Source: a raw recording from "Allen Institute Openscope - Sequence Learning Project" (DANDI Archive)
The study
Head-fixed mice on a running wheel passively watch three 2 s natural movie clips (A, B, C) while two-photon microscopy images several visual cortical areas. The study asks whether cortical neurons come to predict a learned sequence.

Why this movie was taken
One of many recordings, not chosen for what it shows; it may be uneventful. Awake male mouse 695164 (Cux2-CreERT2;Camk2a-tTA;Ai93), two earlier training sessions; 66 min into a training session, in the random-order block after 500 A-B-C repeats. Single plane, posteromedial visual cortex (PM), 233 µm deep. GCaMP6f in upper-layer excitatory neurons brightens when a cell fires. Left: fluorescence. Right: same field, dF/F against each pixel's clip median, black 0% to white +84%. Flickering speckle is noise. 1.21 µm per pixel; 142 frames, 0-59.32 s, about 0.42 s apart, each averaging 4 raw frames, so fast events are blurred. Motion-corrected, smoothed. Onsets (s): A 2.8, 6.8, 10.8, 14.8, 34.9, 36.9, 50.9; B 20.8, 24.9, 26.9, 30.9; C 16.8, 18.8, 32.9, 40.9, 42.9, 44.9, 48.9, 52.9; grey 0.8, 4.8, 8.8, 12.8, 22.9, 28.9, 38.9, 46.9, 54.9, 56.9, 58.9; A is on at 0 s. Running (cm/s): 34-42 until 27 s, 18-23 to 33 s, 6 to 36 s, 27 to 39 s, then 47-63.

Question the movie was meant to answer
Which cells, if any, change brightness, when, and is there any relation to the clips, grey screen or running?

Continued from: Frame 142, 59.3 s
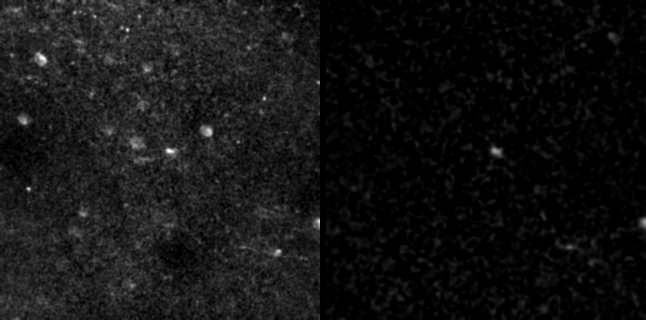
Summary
In this upper-layer PM field, firing is sparse. Spikes admit calcium, GCaMP6f brightens, and the signal usually clears within about a second. Most cells barely leave baseline; the few active ones take turns.

The small central neuron rose in seven of eight 2 s grey periods, twice only faintly before the next clip. It typically starts about half a second into grey and climbs until the clip begins (1.3-2.9, 5.5-6.7, 13.5-14.7, 47.1-48.8 s). In prolonged grey it was active from 55.5 s, fluctuating above baseline to 59.3 s.

A neuron at or beyond the upper-left edge filled its visible arbor at about 7.2, 10.1, 14.7-15.1, 24.0-25.2, 33.7-35.3 and 49.6 s. The first four episodes began in grey, or at its end, the last two inside C clips.

Other cells burst less often, including a lower-left cell at 20.2-21.0 s, a right-edge cell at 26.9-27.8 s and a lower-right cell at 30.7-32.0 s.

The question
Largely answered for one cell and for the neuropil. The central cell's link to grey is stronger than any chance alignment tested by shifting its trace against the stimuli. It ramps before A, B or C and falls to baseline within about 1.6 s of a clip, but missed the 38.9 s grey. A second mouse's PM recording in this study has a cell that rises in seven of eight grey spells, partly while the mouse stands still.

The neuropil haze, measured away from the arbor, rises about 4-5% early in a clip that follows grey, in seven of eight cases, but not consistently when clip follows clip. Similar rises occur in that second mouse and in this mouse's LM.

The upper-left neuron shows no reliable relation to grey. Clip preferences are only hints: a resting-bright cell early in three of four B clips (25.7, 27.3, 31.6 s) and a cell below it early in five of eight C clips. An upper-centre cell often fires near A endings, but also within clips.

Running explains little: fast running accompanied both activity and quiet, and there was only one slow spell. Sequence prediction cannot be judged here.

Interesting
1. The central cell ramps through grey and collapses after clip onset. I think it is a clip-suppressed cell recovering, rather than one predicting the next clip: in other mice, PM neurons inhibited by stimuli ramp the same way, even without trained timing (PMC13496207). I am fairly sure of the ramp, less of the cause. Grey periods of varied length and luminance, with interneuron imaging or silencing, would test it.

2. The upper-left neuron shows different branches in different bursts. One reaches toward the central cell at 14.7 s but its far end fades at 15.1 s, when the trunk is brighter. The field did not shift sideways, yet a small focal change cannot be excluded; branch-specific calcium is possible. One frame is weak evidence. Fast volumetric imaging with a calcium-insensitive red fill would separate these.

3. The beaded process outlasts the branches (16.0-17.7, 26.1 s) and lights without them at 39.5-41.6 s. It may be this neuron's axon, reporting spikes too few to fill the dendrites, or another cell's neurite. The mismatch is convincing; ownership is not. Single-cell labelling and reconstruction, with spikes evoked in that cell, would settle it.

